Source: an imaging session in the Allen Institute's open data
# When the water shrank: a motor cortex ensemble that starts before the first lick and outlasts the last

Late in this session, the mouse's water reward was cut sharply. The animal had been taking about ten licks per reward. Now it touched the spout once and stopped. In the upper layers of its motor cortex, the activity that opened a drink was about as strong as before, but the activity that lasted through it shut off early. And one cell, which had been nearly silent during large drinks, began to answer the lone lick as strongly as any cell recorded.

The session was meant to be about something else. One neuron had been wired to the spout, so that the mouse could earn water by activating it. The mouse succeeded on all 70 completed trials, but the neuron's resting glow would have been enough. The recording therefore shows the circuit under little pressure to learn. Half of its sampled cells, including the wired one, formed a group that was present before the task began and that followed the animal's own actions.

## The circuit and the experiment

Layer 2/3 of motor cortex is a network of excitatory pyramidal cells and inhibitory interneurons. It combines input from sensory cortex, frontal cortex and thalamus, and passes its activity to the deeper cells that reach the brainstem and spinal cord. Its cells can also be trained. In the published version of this task, mice raised the activity of one chosen cell within minutes, while most of its neighbours changed little (Daie and colleagues, 2026, preprint).

Here, 16 hand-picked cells were imaged about 19 times a second, 130 µm deep in the primary motor cortex of a head-fixed, water-restricted male mouse nearly six months old. Their light presumably came from the red calcium indicator jRGECO1a, which in such mice is mostly confined to pyramidal neurons (Dana and colleagues, 2018). Activity is given below as a percentage of each cell's baseline brightness. The mouse had also been injected to label cholinergic axons, but none of the signals can be attributed to them. Its previous experience of the task is unknown.

Two minutes of rest preceded 18 minutes of task. Each trial began with the spout withdrawn and a tone. Whenever one cell, the conditioned neuron, was brighter than a threshold, the spout stepped towards the mouth, and the brighter the cell, the faster it came. If it covered 6 mm, or nine steps, within 10 seconds, the next lick released water. The next trial waited for the cell to quieten.

Two things were changed along the way. The gain, meaning spout speed per unit of brightness, was lowered to 69% of its starting value at about trial 18 and to 31% at about trial 33. The water valve opened for 100 ms on the first ten trials (medium reward), 150 ms on the next 44 (large), 100 ms once more, and 50 ms on the last 15 (small). The volumes were not recorded, and the shortest opening may have delivered very little or nothing.

## 1. The conditioned neuron moved the spout without having to work

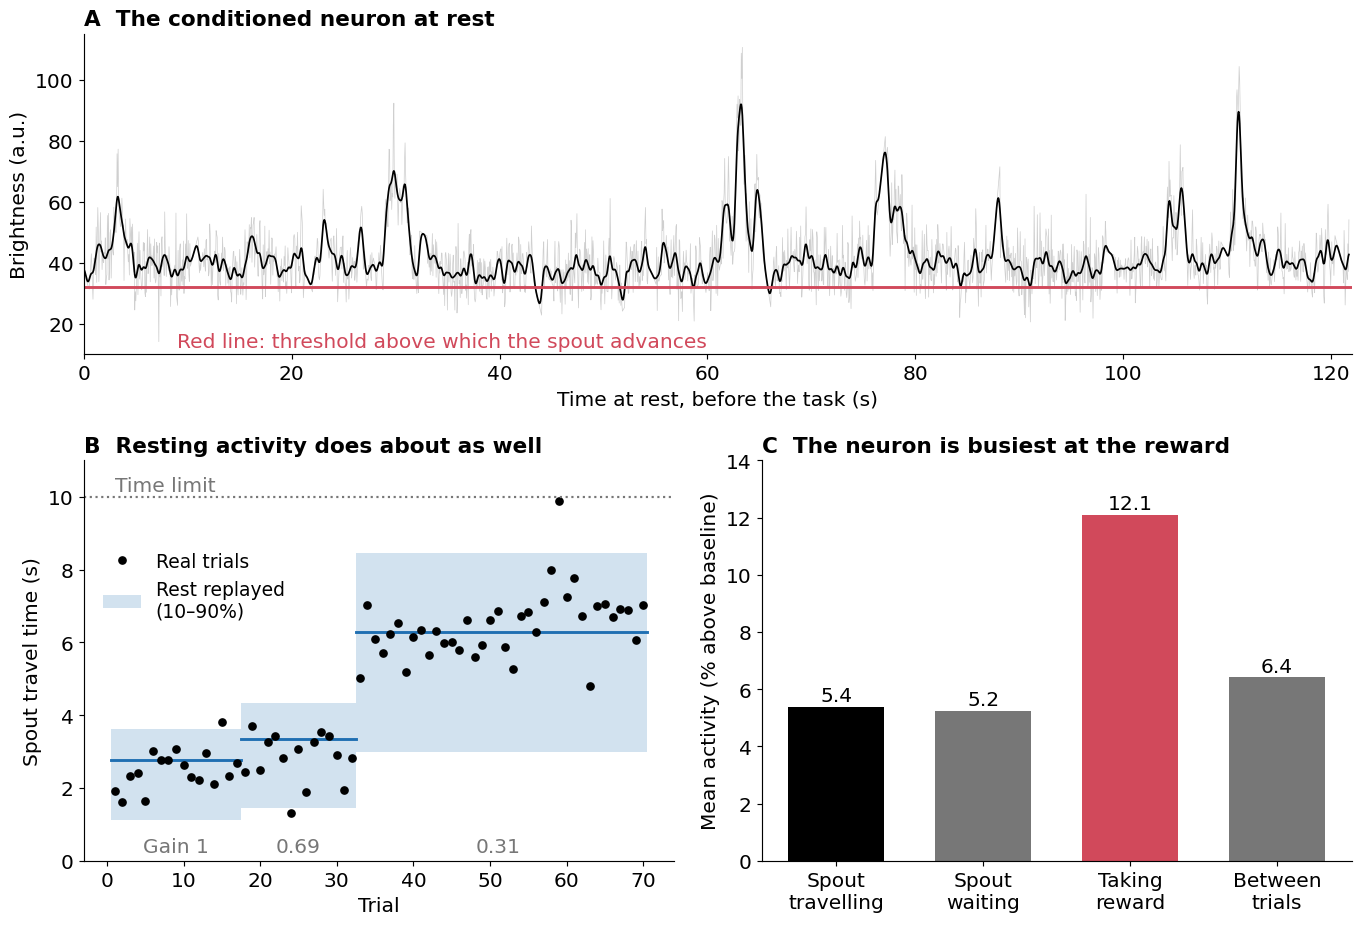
The link between cell and spout was real. Within each gain setting, the spout's step rate followed the conditioned neuron with a correlation of 0.79 to 0.87, against at most 0.62 for any other cell. The delay was about a tenth of a second.

The threshold, however, lay below the cell's baseline. In the published procedure it sits at the median resting brightness. Here the resting cell exceeded it 84% of the time (panel A), so the spout kept stepping forward.

The spout's median travel time was 2.4, 2.9 and 6.4 seconds at the three gains. The cell's activity from the rest period, replayed through the same rule, gives 2.8, 3.3 and 6.3 seconds and never misses the deadline (panel B). Even with its bursts removed, the resting cell brings the spout home in about 7 seconds at the lowest gain.

Nor did the cell favour the period when its activity counted. It averaged 5.4% above baseline while the spout travelled and 5.2% while the spout waited to be licked. It reached 12.1% as the mouse took the reward, when the outcome was already settled (panel C).

There was one hint of adaptation. After the first gain reduction, activity during travel rose from 4.6% to 13.7%. But two trials supplied most of that rise, and after the second, harsher reduction it fell back to 5.2%. There was no trend across the session. The probable reason is that bursts could only hasten a reward that was coming anyway, which gives reinforcement little to work on. The session says nothing against this mouse's ability to learn.

## 2. Half the cells followed the lick, and none clearly followed the tone

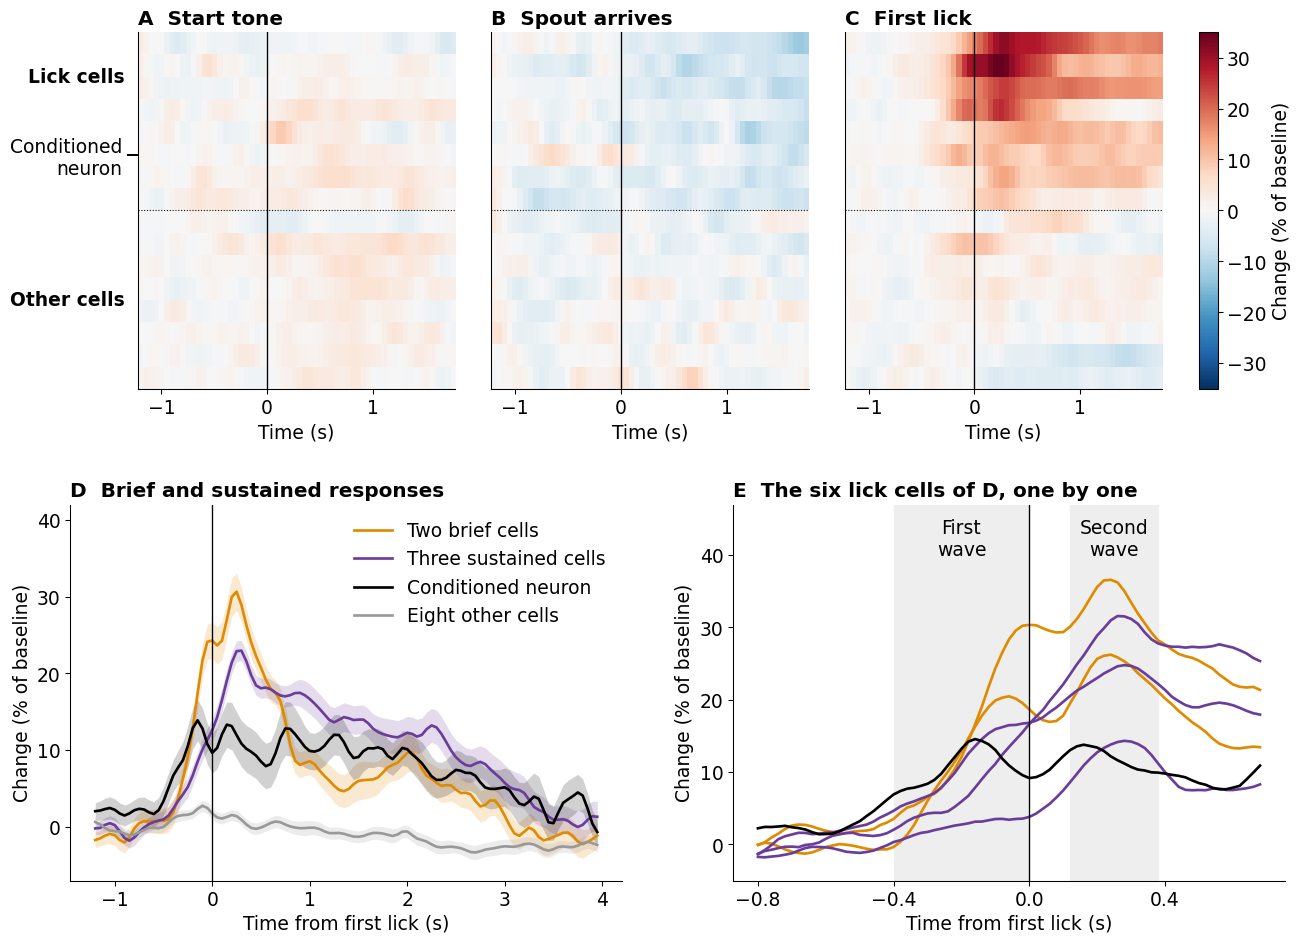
The mouse was in no hurry. It left the spout untouched for a median of 2.4 seconds after arrival, and once for 46 seconds. The median wait grew from 0.9 seconds in the first 17 trials to 4.0 seconds in trials 33 to 54. These delays separate three events that a keen animal runs together: the tone, the spout's arrival and the first lick.

Eight of the 16 cells, called the lick cells here, brightened in the second after the first lick, by about 6 to 26% (panel C). Each exceeded chance, allowing for the number of cells tested. All eight passed on odd trials alone, and seven on even trials alone. The remaining cells changed by 0.5% on average. Seven responses held up across the session, but the conditioned neuron's shrank from 22% in the first 20 trials to 4% in the last 20.

No cell passed the same test for the tone (panel A), although one gave a brief 8% blip and a quarter of the images in that second were lost. None passed it for the spout's arrival on the 38 trials with a wait longer than two seconds (panel B), although all eight responded on those same trials once the mouse licked.

A glow across the whole field does not explain the pattern, since all eight responses survived subtraction of the other cells' average. Seven also survived allowance for measured brain movement. The exception is the cell described in finding 5.

The likeliest source of this activity is input related to the animal's action. That action need not be the tongue's, because a mouse that starts to drink also moves its jaw, face and often its forelimbs.

## 3. Activity came in two waves, the first before the tongue made contact

Six lick cells could be timed well (panels D and E above). Four, including the conditioned neuron, began to rise together about 0.4 seconds before the tongue touched the spout. A second wave peaked about a quarter of a second after contact, as rhythmic licking began.

The cells shared unequally in the two waves. The conditioned neuron reached half of its peak 0.37 seconds before contact, but its peak was low, and it did not clearly start ahead of the next three, which reached half height 0.19 to 0.13 seconds before contact. The last two owed more to the second wave. They reached half height at contact and 0.11 seconds after it, 0.21 seconds behind those three (95% interval 0.10 to 0.27), although one was already rising before the touch. A ninth cell, outside the group, gave a small early pulse that faded too quickly to count as a lick response.

Since contact is what opened the valve, the first wave cannot be a response to water. It more probably reflects the preparation or launch of the movement. The second could reflect touch, taste or the start of the licking rhythm. Timing alone cannot show that one cell drives another.

The cells also differed, by degrees, in how long they stayed on. Two brief cells fell to half their peak by 0.7 to 0.8 seconds, even though licking continued, and kept only a low tail. Three sustained cells stayed up throughout the drink. Both sets also rose, by 14% and 17%, on eight premature licks that brought no water.

## 4. A smaller reward left the opening response as strong and shortened the rest

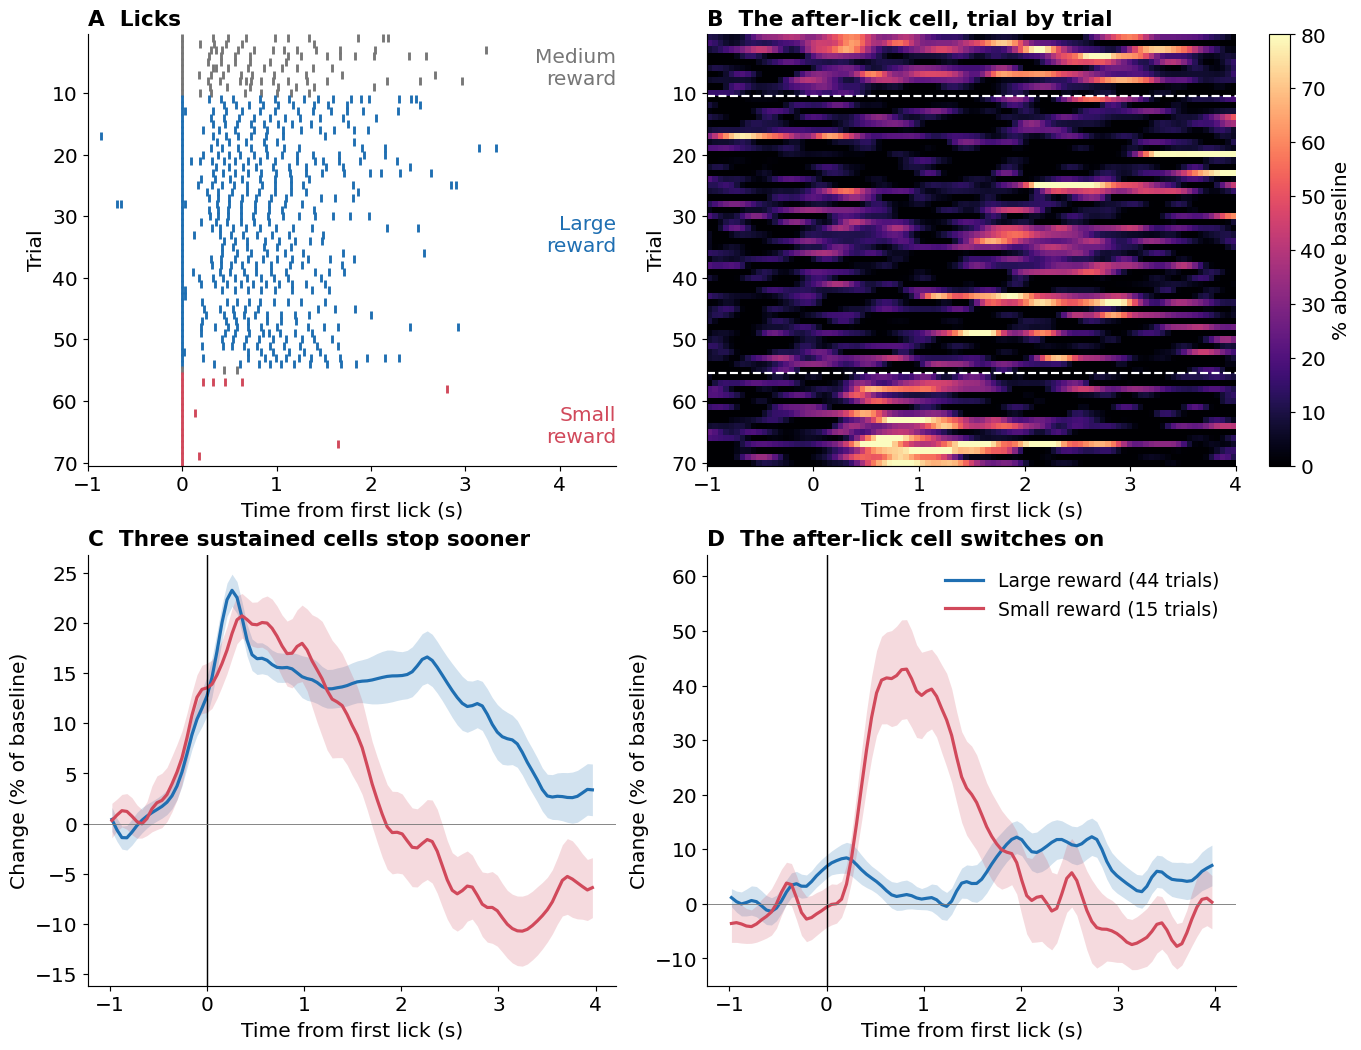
With the large reward, the mouse made a long first contact of about 0.2 seconds, then licked about seven times a second in a bout that ended after some 1.7 seconds. With the small reward, the rhythmic part disappeared (panel A). The median count in the first two seconds fell from ten licks to one. Two or fewer contacts occurred on 14 of 15 small-reward trials, against 1 of 44 large-reward trials.

The abruptness points to the valve more than to gradually fading thirst. Thirst may still have contributed: the one medium reward just before the cut drew only three licks, whereas the same reward drew eight or nine at the start of the session.

The size of the opening response hardly changed. In the first half second, the brief cells rose by 25% with the large reward and 24% with the small. The sustained cells rose by 19% and 17%. Its shape did change: with the small reward, the brief cells peaked at contact and lacked the second wave.

The larger difference came later (panel C). Between two and three seconds after contact, the sustained cells were still 14% above their pre-lick level after a large reward, but 5% below it after a small one (p < 0.001). Their response fell to half at 2.9 seconds in the first case and 1.5 seconds in the second. The brief cells lost their tail too. Part of the undershoot was shared by the non-responding cells and may be a change in background light, but the difference between rewards remained without it.

Counted from the last lick, the two endings were alike, at roughly 1.6 and 1.5 seconds, each uncertain by half a second or more. The sustained cells thus outlasted the tongue's final contact by a similar margin after ten licks or one. The indicator is unlikely to be responsible, as its signal halves in under 0.2 seconds in visual cortex of such mice (Dana and colleagues, 2018).

A plausible reading is that the brief cells mainly receive a signal for starting an action, while the sustained cells follow the whole episode, including swallowing or settling afterwards. Neither needs to represent the reward's value to behave this way.

## 5. One cell switched on when the drink was cut short

One lick cell, the after-lick cell, behaved differently (panels B and D above). Between 0.5 and 1.3 seconds after contact, it rose by only 1% with the large reward. With the small reward it rose by 40%, peaking at about 0.8 seconds. Its response exceeded 20% on 12 of 15 small-reward trials and on 1 of 44 large-reward trials. No other cell changed nearly as much, and the difference was beyond chance even allowing for a search among 16 cells (p < 0.005).

The cell had not simply drifted into a more active state. Its response was still 1% over the last 15 large rewards, and its activity away from licking was about 7% both before and after the cut. The response appeared to strengthen with repeated small rewards, from 26% on the first five to 66% on the last five, though that trend rests on few trials (p = 0.03).

This looks like a signal for a disappointing outcome, and there is precedent. Neurons in monkey motor and premotor cortex fire more after unrewarded trials, in a way that movement differences did not explain (Ramkumar and colleagues, 2016).

Three observations argue for a plainer account here. First, the cell also rose by about 10% when fully rewarded bouts ended, though strongly on only about a quarter of them. Second, it was not tied to endings. With the medium rewards that opened the session it rose by 16% while the mouse was still licking, and it also burst with the other lick cells at rest. Third, the brain shifted slightly after licking stopped, probably because the body moved. That shift peaked about 2.5 to 3 seconds after contact with large rewards, and about 1 second after contact with small ones. Around the time of the cell's new response it averaged 0.9 µm, against 0.5 µm before the cut.

Such shifts are tiny beside a cell body, but the brain's position was sampled only once a second, so an optical contribution cannot be excluded. Allowing for brain movement reduced the difference between rewards from 39 to 24 percentage points.

The best guess is that this cell takes part in a body movement, perhaps a change of posture, that often follows a drink, and that a poor reward makes that act earlier and more vigorous. An additional signal about the outcome remains possible, since measured movement explained less than half of the difference.

## 6. The same group was already active together at rest

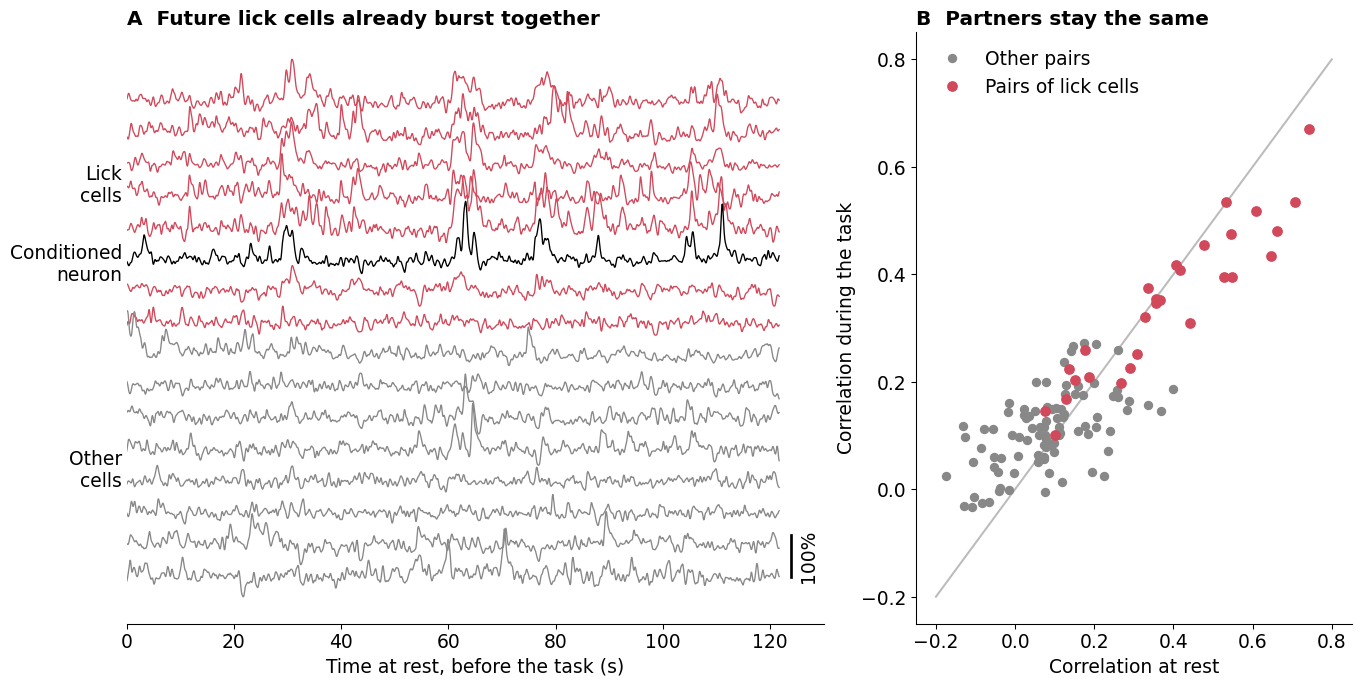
Before the task, with no tones or water, the future lick cells burst together in episodes lasting up to several seconds (panel A). Their average pairwise correlation was 0.39, against 0.07 among the other eight cells. Of the 12,870 ways to choose eight cells from 16, the set defined later by licking was in the most correlated 0.1% at rest. Membership was graded, and the weakest lick cell was only loosely attached.

The conditioned neuron was a core member, with correlations of 0.53 to 0.65 to its three closest partners. These were not duplicate views of one cell, because their frame-to-frame noise was nearly independent. Nor were they just shared background: removing the other cells' common signal left the group's correlation at 0.37.

The task barely rearranged these relationships (panel B). Across all 120 pairs, correlation at rest predicted correlation during the task with r = 0.87, or 0.85 with the periods around licks left out.

The group did not need water to become strongly active. It produced nine resting bursts at least as large as its typical response to a reward. The largest reached 66%, above the 52% of its strongest first-lick response. During the task, 17 of 68 comparable bursts came away from any recorded lick. Between drinks, the group's activity tracked small shifts of the brain (r = 0.41), while that of the other cells did not (r = 0.02). At rest the link was weaker (r about 0.2).

The name lick cells is therefore too narrow. They probably form an ensemble engaged by bouts of movement or arousal, of which drinking is the one this apparatus could time. Shared input, mutual excitation or both could bind them. Acetylcholine is one candidate, since cholinergic axons across mouse cortex follow arousal and movement (Collins and colleagues, 2023), but that is a guess. Any broadcast signal would also have to explain why half the cells took so little part.

## What this session shows, and what it leaves open

In this one mouse, a pre-existing ensemble in superficial motor cortex became active just before a drink. Some members faded quickly, and others outlasted the last lick. Cutting the reward spared the onset, shortened what followed and brought out one cell that large drinks had left quiet. The neuron chosen to control the spout belonged to this ensemble, with no lasting sign of having been trained.

Sixteen selected cells cannot give the true share of such neurons in motor cortex. The reward was cut only once, at the end, and was never restored. No pupil or body measurements were available, so movement, arousal and disappointment cannot be fully separated. The deciding test would mix small and large rewards unpredictably while tracking the face and paws. If the after-lick cell still distinguished the rewards when the movements matched, that would point to the outcome itself.

